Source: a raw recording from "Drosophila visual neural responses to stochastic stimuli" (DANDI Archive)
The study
The authors altered ion channel expression in single neuron types of the motion-detection circuit of living Drosophila, to ask how the timing of excitatory and inhibitory inputs sets the speed tuning of the direction-selective cells T4 (light edges) and T5 (dark edges).

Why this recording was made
It is one of many imaging sessions measuring visual responses of individual cell types. Here Mi1, an excitatory medulla input to T4, overexpresses the potassium channel slowpoke; other files show Mi1 with the sodium channel NaChBac. The fly is female. Mi1 axons in the optic lobe carry GCaMP6f (brighter when calcium rises; excitation 930 nm). One greyscale fluorescence panel. The clip is an excerpt (raw frames 9413-10192 of 11576), 4 raw frames averaged per movie frame, about 0.31 s apart, 0-59.69 s in clip time; this relies on the stated 13 Hz (the series header says 3 Hz, taken to be an error). Visual stimuli were used in the session, but what was shown during the clip is not stored. Stripes or uniform flicker are probably stray stimulus light. Frames appear motion-corrected; jumps and black margins can remain, and 28 strongly shifted raw frames were moved back. Smoothed by 1 px, fixed contrast, no bleaching correction; scale not recorded; orientation may be rotated or mirrored. The excerpt was not chosen for its content and may be uneventful.

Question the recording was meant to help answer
How does calcium in Mi1 axons vary over time during visual stimulation when slowpoke is overexpressed, and does it differ between parts of the field?

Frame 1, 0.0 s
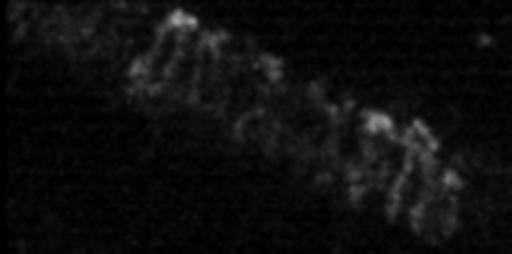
The Mi1 neurons here form part of the fly's ON motion pathway, with one Mi1 normally serving each column of the medulla and so each point in visual space. Known wiring has photoreceptors driving L1, whose glutamate inhibits Mi1, with GABA also shaping its responses (PMC6845231). A brightening lowers L1 output, so Mi1 depolarizes, calcium enters, and its axon releases acetylcholine onto T4 dendrites in M10, the innermost layer of the medulla (PMC5435463). T4 compares this excitation with differently timed inputs from neighbouring columns. Slowpoke is a calcium-activated potassium channel, so extra copies should speed repolarization and probably shorten or shrink Mi1's calcium responses. GCaMP6f tests this, though its own kinetics and the 0.31 s sampling will blur the fastest changes.

In this frame, the Mi1 neurites run as roughly parallel columns across a band of neuropil, with thin shafts linking swollen arbors at its two edges. Mi1 branches in M1 and M5, where it receives input, and in M9/10, its output region (PMC6845231); which of these the band spans cannot be settled here. GCaMP6f is brightest in a few arbors along one edge, at both ends of the band, and weak in the middle columns. One frame cannot tell active columns from those with more sensor or better focus, so this is only the starting reference.

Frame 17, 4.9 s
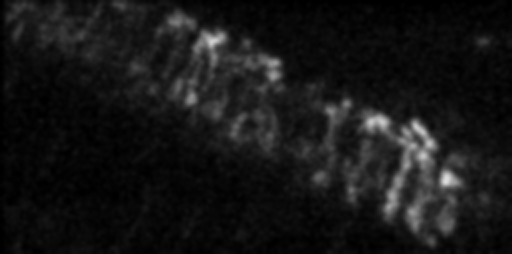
Calcium in the Mi1 axons probably fell and then rose again, as expected if their columns were dimmed and then brightened. GCaMP6f drops along nearly the whole band by 0.9 s, partly recovers by 2.5 s, wavers, and is strongest at 4.9 s. In the brightest columns, arbors and connecting shafts rise together, which fits depolarization opening calcium channels along the axon rather than at one terminal.

The columns do not act as one. One arbor at the far end of the band is bright again by 1.5 s while its neighbours are still dim, and at the opposite end the initially brightest arbor finishes dimmer as the adjacent column brightens. Different local light histories could produce this, but the columns also look sharper at 4.9 s, so a small focal shift may contribute. Extra slowpoke could help calcium fall quickly; without stimulus timing or a control, this interval cannot show that.

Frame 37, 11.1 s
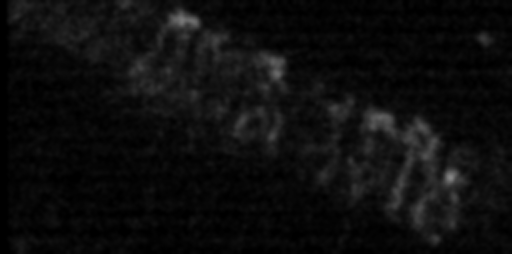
Mi1 calcium probably climbed to a broad shared high and then fell sharply, as when light rises across many columns and L1's glutamatergic inhibition then returns. GCaMP6f rises by about a third from 4.9 s to a first crest at 6.2 s, sags until 7.4 s, crests again at 8.0 s, and has halved across the band by 8.9 s; it then stays low, with most columns at their dimmest of this interval at 11.1 s. The end terminal and the arched arbor are brightest at the first crest, the outermost arbor at the second. Arbors and shafts change together, supporting depolarization along the whole axon.

The columns decline differently. Beside the end terminal, the paired shafts keep about half their signal at 8.9 s and fade gradually, while the neighbouring arched arbor loses two thirds by then and partly recovers at 10.2 s. Different local light histories could explain this. An isolated spot outside the band brightens slightly at 8.9 s, so a small focal shift may add to the drop, but the low persists for over two seconds. Slowpoke could hasten the fall by repolarizing Mi1, but its share cannot be separated here.

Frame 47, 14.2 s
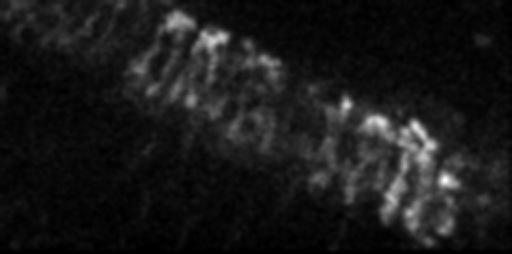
Mi1 calcium probably stayed low until about 12.6 s and then roughly doubled across the band, as expected if L1's glutamatergic inhibition persisted and was then relieved by brightening. GCaMP6f first rises by 13.2 s in the end pair of columns and in the paired-shaft arbor toward the opposite end; by 14.2 s the arched and outermost arbors and their shafts have followed, while the middle columns gain less. This staggered rise would fit inhibition lifting at different times in different columns.

Tissue movement smears the columns at 13.5 s, and the isolated spot is fainter at 14.2 s than at 11.7 s, so depth is not perfectly constant. However, the forked column shows the same branch tip brighter at 12.6, 13.2 and 14.2 s, so the axons brightened in much the same plane. The fine neurites that appear outside the band number about one per column, so they are probably Mi1 shafts running to another layer, and their brightening may itself report calcium. The preceding low lasted about four seconds through changes of focus, which favours a shared calcium decline. Slowpoke's effect cannot be judged from this rise.

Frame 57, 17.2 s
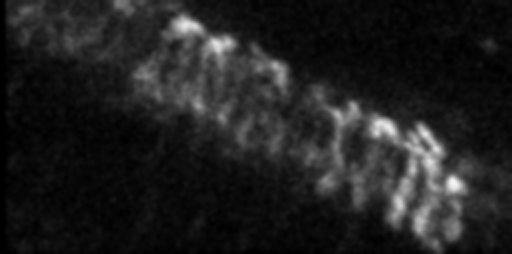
Mi1 calcium probably dipped briefly and then climbed to a higher shared level, as a short dimming followed by stronger brightening would produce: L1's glutamatergic inhibition returns, then lifts. GCaMP6f falls by about a sixth across the band from 14.8 to 15.7 s, exceeds its earlier level by 16.3 s and is about a quarter above it at 16.9 and 17.2 s. Arbors and shafts dim together, most clearly at the triangular end terminal and in the arched arbor. The adjacent slit-shaped arbor loses less, so the columns may differ in light history or sensor level.

The main arbors keep their outlines through the dip, and the isolated spot does not brighten as they dim. Blurring at 15.7 to 16.0 s nevertheless means that movement may have deepened it. By 17.2 s a forked column beside the central gap has become clear while the middle ring blurs, so some of that column's gain is probably focal, but arbors along most of the band have brightened too. Mi1 thus reaches and holds a high level with extra slowpoke present, which cannot reveal how much the channel trims it.

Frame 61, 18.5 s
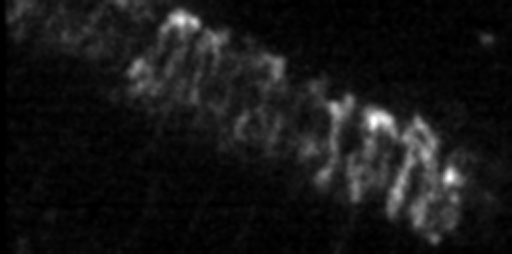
Mi1 calcium probably rose in the columns around the arched arbor, as expected if local brightening relieved L1's glutamatergic inhibition and Mi1 depolarized. After a slight dip at 17.5 s, GCaMP6f climbs in the arched arbor through 17.8 s to a peak at 18.2 s, and the neurites beneath it strengthen too. The triangular terminal and slit-shaped arbor also brighten by 17.8 s, but the slit gains no more by 18.2 s. Outlines stay steady from 17.8 to 18.2 s, so the arched arbor's continued, local rise is better explained by calcium than by movement.

Mi1 calcium then probably began a shared fall at 18.5 s, as if inhibition returned widely. GCaMP6f drops by about a quarter to a third in the paired-shaft, outermost and slit-shaped arbors, the triangular terminal and the middle columns, but less in the arched arbor, which stays as bright as at 17.8 s. The isolated spot does not change, so a large depth shift is unlikely, although one tip of the forked column fades far more than the other and the slit-shaped arbor alters in form. Extra slowpoke could speed such a repolarization, but this drop cannot measure it.

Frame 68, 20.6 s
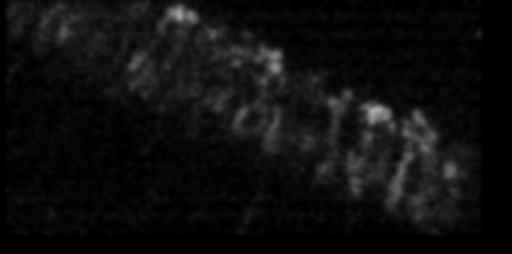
Mi1 calcium probably declined across the band in steps, with brief partial recoveries, as L1's glutamatergic inhibition returning unevenly would produce. GCaMP6f falls from 18.5 to 19.1 s in the arched and slit-shaped arbors, their shafts and the triangular terminal, is stronger in all of them by 19.7 s with outlines largely preserved, and by 20.6 s has lost over a third of its 18.5 s level across the band. The faster alternation on the way down (dim at 20.0, brighter at 20.3, dim at 20.6 s) is harder to assign to calcium, because tissue displacement is large by 20.3 s.

The columns decline unequally: the arched arbor rebounds at 19.7 and 20.3 s, while the triangular terminal fades to less than half. In the middle columns, the ring-like neurites and the arbor above them are clearer at 20.3 s than at 18.5 s. Different local light histories are possible, but a new focal plane probably explains some of this contrast. The stepwise fall shows no single abrupt shutoff that could be credited to slowpoke.

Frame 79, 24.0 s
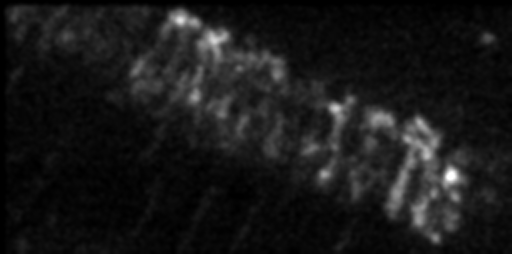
Mi1 calcium probably stayed low for about two seconds, apart from a small rebound, and then rose across most of the band, as expected if L1's inhibition persisted and lifted somewhat earlier in some columns than others. GCaMP6f drops along most of the band by 21.2 s, although the terminal at the end of the band beyond the slit-shaped arbor keeps its low signal. By 22.2 s the arched and slit-shaped arbors and their shafts have partly recovered, while that terminal has not; all but the terminal then dim at 22.8 s.

The clearest change comes between 23.4 and 24.0 s, about ten seconds after the rise near 14 s. The end terminal brightens sharply, as do the slit-shaped arbor with its shafts and columns toward the opposite end, whereas the arched arbor gains only modestly. Outlines near the slit stay steady and the isolated spot persists, supporting a calcium rise there. Focus still contributes elsewhere: one tip of the forked column dominates and the middle ring loses its form by 24.0 s. Slowpoke overexpression has not abolished strong responses, if this rise is calcium.

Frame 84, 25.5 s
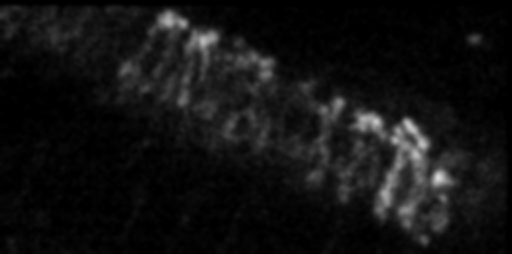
Mi1 calcium probably peaked in the columns around the arched and slit-shaped arbors and then declined gradually, as if L1's inhibition lifted quickly and returned more slowly or unevenly. The arched arbor, which had lagged at 24.0 s, brightens within one sample to match its neighbours at 24.3 s. The end terminal beyond the slit also peaks then, with the slit's shafts strengthening alongside. These outlines hold, so calcium is a good explanation for the rise.

The fall takes about a second. The end terminal dims steadily from 24.6 s, while the arched arbor stays strong until 24.9 s and the slit-shaped arbor keeps much of its signal at 25.5 s. GCaMP6f usually decays faster than this, so calcium entry probably tapered rather than stopped at once. That gives no sign of unusually rapid shutoff by slowpoke, though the stimulus is unknown.

Focus explains part of the change: fine neurites outside the band fade and the middle ring reappears by 24.6 to 24.9 s, as the forked column loses its lower swelling.

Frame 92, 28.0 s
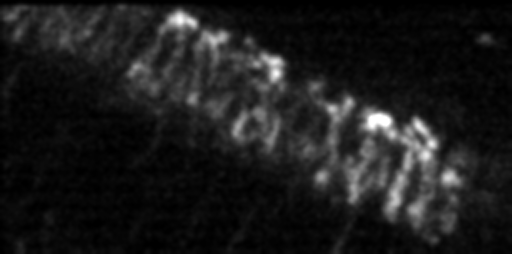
Mi1 calcium probably fell in two steps across many columns, then rose steeply, most of all in the arched arbor, as expected if L1's glutamatergic inhibition returned and was then relieved by local brightening. After holding at 25.8 s, GCaMP6f drops along most of the band by 26.5 s, rebounds at 26.8 s in most arbors and especially the triangular terminal, and is lowest at 27.4 s. Most columns then nearly double by 27.7 s.

The sharpest local change comes within the next sample. By 28.0 s the arched arbor far outshines its neighbours and the shafts beneath it strengthen, while the slit-shaped arbor gains only modestly and keeps its outline. This contrast favours local calcium entry over a uniform shift. The middle ring and the arbor above it also brighten, but the ring changes form, so focus may contribute there. Fine neurites outside the band were clearer at 26.8 s, when the arched arbor was only half as bright, so their visibility does not predict its brightening. Slowpoke overexpression evidently leaves room for fast, strong rises, if this is calcium.

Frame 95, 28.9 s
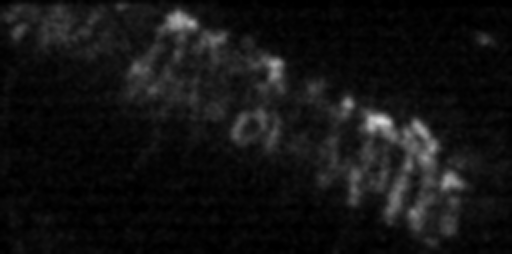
Mi1 calcium probably declined across most columns for about a second after the 28.0 s peak, as expected if L1's glutamatergic inhibition returned and Mi1 repolarized. GCaMP6f falls in arbors and shafts together, already clearly by 28.3 s in the slit-shaped arbor and its shafts, and more slowly after that. The arched arbor keeps fading through 28.9 s yet stays among the brightest; it was near the display limit at 28.0 s, so its early loss may be underestimated.

The end terminal beyond the slit keeps much of its signal, so its calcium entry may have lasted longer. The forked column instead loses nearly everything except one branch tip. That selective loss, the middle ring becoming a cleaner closed loop and the fading of fine neurites outside the band point to a focal drift, which probably exaggerates the fall. The gradual decay again shows no obviously rapid shutoff by slowpoke, but sensor kinetics and unknown light history prevent a test.

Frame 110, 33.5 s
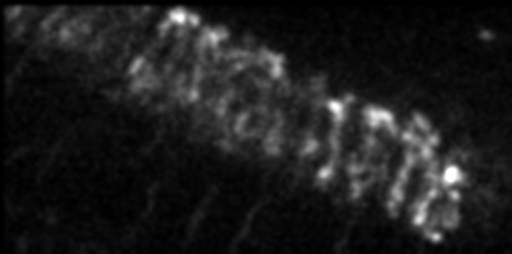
Mi1 calcium probably stayed low for about four seconds, apart from small rebounds, then rose strongly across the band, as expected if L1's glutamatergic inhibition persisted and was then relieved by brightening. GCaMP6f falls by 29.5 s, partly recovers at 30.2 s and again at 31.4 s, when the arched arbor, forked column and end terminal gain most, and sinks to its low at 32.6 s. Between 32.9 and 33.5 s nearly every column brightens, arbors and shafts together, and the band more than doubles, about ten seconds after the rise near 24 s. The low was therefore neither bleaching nor lasting suppression by slowpoke.

The columns gain unequally. The end terminal beyond the slit reaches the display limit at twice its 28.9 s level and the shaft beside it also far exceeds its own, whereas the arched and slit-shaped arbors exceed theirs by only about a quarter. Local light history could explain this, but focus contributes: fine neurites outside the band strengthen more than the band itself at 33.5 s and the middle ring loses its closed form. The forked column's shaft had already reappeared by 30.2 s while neighbours stayed dim, so part of its gain is probably focal.

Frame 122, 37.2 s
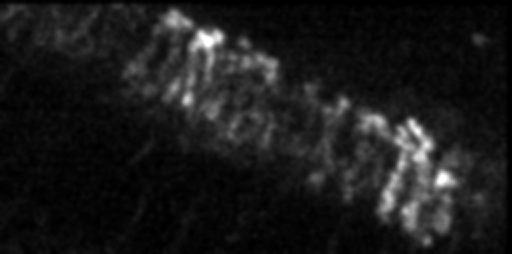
Mi1 calcium probably stayed high across most of the band throughout this interval, as if brightening kept L1's glutamatergic inhibition low for several seconds. GCaMP6f in the band varies by only about a fifth between 33.5 and 37.2 s, and the end terminal beyond the slit stays at or near the display limit. GCaMP6f would normally fade within about a second, so calcium entry was probably sustained or repeated, and extra slowpoke did not cut it short.

Within this high phase, the paired-shaft arbor toward the opposite end is stronger at 37.2 s than at 33.5 s, while the arched arbor wavers and ends somewhat lower. These opposite trends could reflect different light histories, but the arched arbor changes as much from one sample to the next, and the forked column's brighter tip has switched branches by 37.2 s, so the focal plane differs too. The forked column's sharp loss at 37.2 s is probably mostly focal, since its neighbours do not share it.

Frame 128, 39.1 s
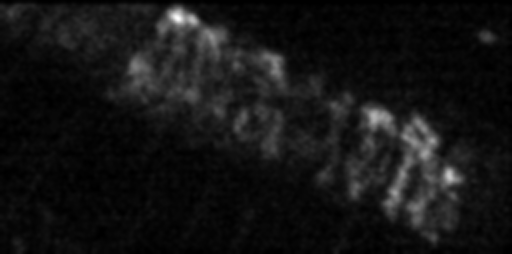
Mi1 calcium probably rose around the arched arbor and then fell in most columns within one sample, as expected if L1's glutamatergic inhibition lifted locally before returning more widely. GCaMP6f climbs in the arched arbor from 37.5 s to a peak at 38.2 s, when the neurites beneath it also strengthen, while the slit-shaped arbor holds its level. By 38.5 s the band as a whole has lost about a third of its signal, arbors and shafts together.

The end terminal beyond the slit leaves the display limit by 38.5 s. It stays well below its earlier level at 38.8 s, even though fine neurites outside the band are visible again, much as at 38.2 s. Its long brightness therefore probably reflected sustained calcium entry, not just a high sensor level.

Toward the opposite end, the outermost arbor stays bright while the neighbour with paired shafts fades, and the arched arbor also rebounds at 38.8 s, so the columns may differ in light history. Focus contributes: at 39.1 s the shafts blur, the isolated spot brightens and the middle ring clears. Slowpoke's part in the fall remains unresolved.

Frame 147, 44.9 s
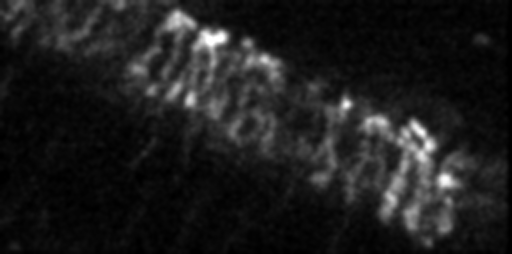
Mi1 calcium probably fell across the band after 40.9 s, stayed low for over two seconds and then rebuilt strongly, as if L1's glutamatergic inhibition returned, eased only briefly and then lifted. The arched arbor is bright at 40.0 and 40.9 s, and GCaMP6f then drops in nearly every arbor and shaft by 41.5 s, although the outermost arbor toward the opposite end keeps more signal. After a weak rebound near 43.1 s and a second dip at 43.7 s, it jumps by 44.0 s and is steep again by 44.9 s, again ruling out bleaching or lasting suppression by slowpoke. This low follows that near 32 s by about ten seconds, as that one followed the low near 22 s, so Mi1 is probably being driven by a repeating input.

Blur and a brighter isolated spot at 41.8 s mark a change of depth, but the axons were already as dim at 41.5 s and stayed so at 42.5 s, so focus does not explain the low. At 40.9 and 44.9 s the spot is faint and the same tip of the forked column is brighter, so these times compare better. Between them, the slit-shaped arbor, end terminal and paired-shaft arbor strengthen while the arched arbor does not, favouring unequal calcium across columns, though the clearer middle ring at 44.9 s shows that depth still differs somewhat.

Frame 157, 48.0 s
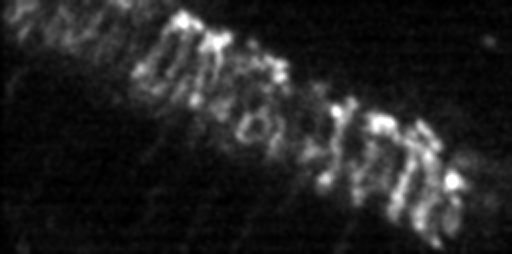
Mi1 calcium probably stayed high with two brief dips and then rose steeply, most of all around the arched arbor, as if L1's glutamatergic inhibition returned briefly and then lifted more strongly in some columns. GCaMP6f falls in most columns by 45.5 s, climbs past its 44.9 s level by 46.8 s, and dips again at 47.4 s. By 48.0 s the band is over half brighter than at the dip: the arched arbor, the end terminal beyond the slit and the forked column, shaft included, all far exceed their 44.9 s levels, whereas the slit-shaped arbor barely does, though its shafts strengthen.

The forked column's brightest tip switches to the other branch by 46.5 s, so its gain since 44.9 s is partly focal. From 47.4 to 48.0 s, however, its outline and those of the arched and slit-shaped arbors hold, and the isolated spot changes little, which favours calcium. The middle ring sharpens, so some focal change remains. Rises this strong show that extra slowpoke still permits vigorous responses.

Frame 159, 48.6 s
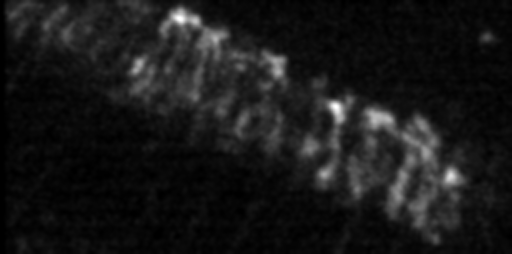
Mi1 calcium probably began falling across the band straight after the 48.0 s peak, as expected if L1's glutamatergic inhibition returned and Mi1 repolarized. By 48.3 s, GCaMP6f has dropped in the arched arbor, the end terminal beyond the slit, the forked column and the paired shafts toward the opposite end, while their outlines largely hold. The slit-shaped arbor loses less than its shafts, so the columns, or parts of one arbor, may not decline equally. The arched arbor and end terminal were near the display limit, which hides the true size of their early loss.

The further dimming at 48.6 s is less secure. The slit-shaped arbor blurs, fine neurites outside the band fade, and one tip of the forked column brightens again while its other branch fades, so the focal plane probably moved. Extra slowpoke could hasten the first fall, but calcium entry simply ending would fit GCaMP6f's decay equally well.

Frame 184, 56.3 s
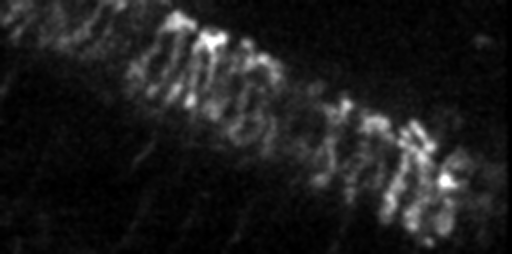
Mi1 calcium probably sank across the band for several seconds and then rebuilt over about four, as if L1's glutamatergic inhibition returned widely and lifted gradually. The arched arbor holds its GCaMP6f signal at 49.8 s while the end terminal and forked column fade, but nearly every arbor and shaft is dim at 51.1 and 52.3 s. Most recover by 53.2 s, sag at 54.2 s and strengthen further by 55.1 s, so this low was reversible, despite extra slowpoke. It falls about ten seconds after the low near 42 s, continuing the recurrent pattern.

The tissue moves during the low: axons blur at 51.1 s, and the shifted edge of the imaged area then cuts off the isolated spot, so its disappearance says nothing about depth. The low nevertheless continues at 52.3 s, after the spot returns. Fine neurites outside the band are faint then and stronger from 53.5 s, much as the axons are.

Between 55.1 and 56.3 s, the axons dip together at 56.0 s and recover, as a brief return of inhibition would produce. The slit-shaped and paired-shaft arbors regain their 55.1 s levels, the arched arbor slightly less, a difference too small to show unequal calcium. The forked column's lost branch tip is probably focal.

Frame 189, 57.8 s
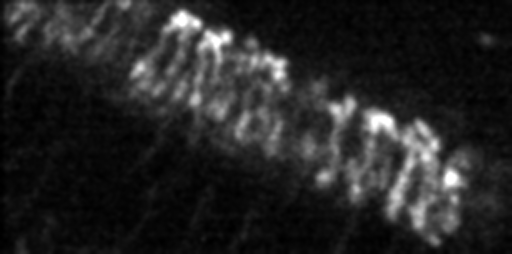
Mi1 calcium probably reached two high crests, as if L1's glutamatergic inhibition eased, partly returned and eased again. GCaMP6f strengthens across the band by 56.6 s, when the paired-shaft and slit-shaped arbors are at their brightest of the interval, even though movement blurs them. It declines through 57.2 s and is equally high at 57.8 s, when the arched arbor reaches the display limit and the shafts beneath it are clearer. The end terminal beyond the slit stays near that limit, so its own changes are partly hidden. These crests come about ten seconds after that at 48 s.

Tissue movement contributes to the alternation: the forked column's brighter tip switches, and the columns blur at 56.6 and 57.2 s. The clearest comparison is between 56.9 and 57.8 s, when outlines match closely. Between them the arched arbor gains more than the paired-shaft arbor, favouring unequal calcium entry, although small depth differences remain. The 57.2 s dip is softened by blur, so it cannot measure slowpoke's repolarizing effect; the renewed rise shows only that excitation still gets through.

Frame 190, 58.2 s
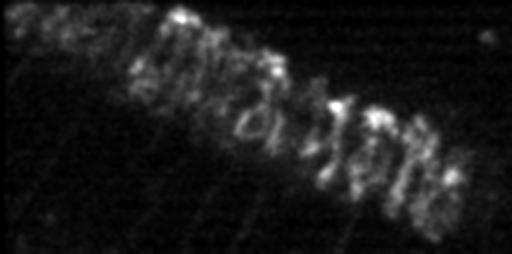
Mi1 calcium probably began to fall in many columns between these two samples, while the axons also shifted in depth, so the size of the drop is uncertain. The paired-shaft arbor and its shafts lose about half their GCaMP6f signal and the shafts dissolve into a faint haze, yet within the same 0.31 s the middle ring turns from two parallel sides into a closed loop with a stalk. In the forked column, one branch tip brightens as the other fades, and the swelling beside its shaft becomes clearer. New neurite shapes appearing while others vanish show that a new focal plane contributes.

A calcium decline is likely as well: the slit-shaped arbor and its shafts lose about a third and the end terminal nearly as much, while the arched arbor stays bright but less saturated. GCaMP6f could lose this much where L1's inhibition returned and calcium entry stopped. Because focus changed at the same moment, the loss in the paired shafts should not be read as rapid repolarization by slowpoke.

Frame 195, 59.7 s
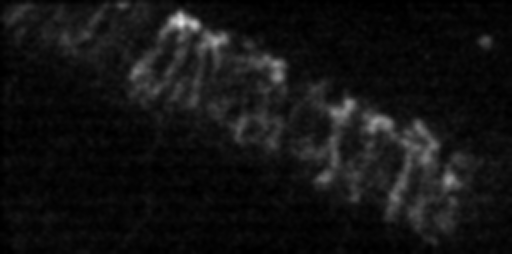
Mi1 calcium probably declined across most columns as the clip ended, as expected if L1's glutamatergic inhibition returned and the axons repolarized. Between 58.2 and 58.8 s, GCaMP6f falls in the arched arbor and in the forked column, whose bright tip holds until 58.5 s; both keep their outlines, which favours calcium, although the middle ring blurs. After a partial rebound at 59.1 s, the arched arbor and end terminal dim again between 59.4 and 59.7 s.

The focal plane probably moved by 59.4 s: the forked column's tips even out, much as at 57.8 s, and the paired shafts have distinct outlines again. Even so, their arbor stays at about half its 57.8 s brightness, so the loss that began at 58.2 s was probably largely calcium rather than focus.

Over the whole clip, Mi1 calcium probably rose and fell about every ten seconds across nearly all columns despite extra slowpoke, with the arched and outermost arbors running somewhat behind the end terminal. Without stimulus timing or a control, slowpoke's effect remains unmeasured.

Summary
Mi1 carries ON signals from each medulla column to T4. Known wiring has brightening reduce L1's glutamatergic inhibition, so Mi1 depolarizes, calcium enters and acetylcholine is released. Slowpoke should oppose this by speeding repolarization.

Mi1 calcium probably rose and fell together across the band about every 10 s. GCaMP6f was high at roughly 5-8, 14-19, 24-26 with a second crest at 28, 33.5-39, 44.5-49 and 54-59 s, and about half as bright near 0-3, 9-13, 20.5-23, 29.5-33, 41-44 and 51-52.5 s. Arbors and shafts changed together. The cycle shows neither in an isolated spot outside the band nor in the forked column's focus-sensitive tips, so focal shifts do not explain it, and the repeated recoveries exclude bleaching or lasting suppression. Briefer dips and crests, such as those at 15.7, 28.0, 48.0 and 58.2 s, ride on the cycle, and focal shifts affect some of them.

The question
The movie answers this partly. Calcium in slowpoke-overexpressing Mi1 axons probably alternates between high and low phases of about 5 s each. A 10 s cycle is also the strongest rhythm in recordings from five other flies, two with slowpoke and three with NaChBac, so it probably follows a repeating stimulus, although none is stored. Columns share most of the variation. They differ modestly: the arched and outermost arbors ran about 0.5-0.8 s behind the end terminal and paired-shaft arbor, as at 24.0 s, when the arched arbor lagged, and at 49.8 s, when it outlasted the end terminal. Many other contrasts between columns changed with focus. Without stimulus timing and unmanipulated Mi1, slowpoke's effect cannot be judged; other laboratories saw normal Mi1 peak and then settle to a plateau within 2 s of a light step (PMC6845231).

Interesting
1. The arched arbor's calcium tended to run behind the end terminal's in each of the six cycles. Its column may see a slow stimulus later or receive different inhibition, though saturation or depth could add to the delay. Confidence is moderate. Receptive-field mapping with a calcium-insensitive red reference would test it.

2. The slit-shaped arbor changed slightly less than its shafts during bright phases. Calcium entry or buffering may differ along one axon, although depth, overlapping axons or saturation could mimic this. Confidence is low. Volumetric imaging of single labelled Mi1 cells, with tagged slowpoke and calcium channels, would test it.

3. Fine neurites outside the band, about one per column, brightened with the axons. They are probably Mi1 shafts running to another layer, which would show calcium rising along the whole cell. Confidence is moderate, since focus also affects them. A z-stack through the same columns would settle it.

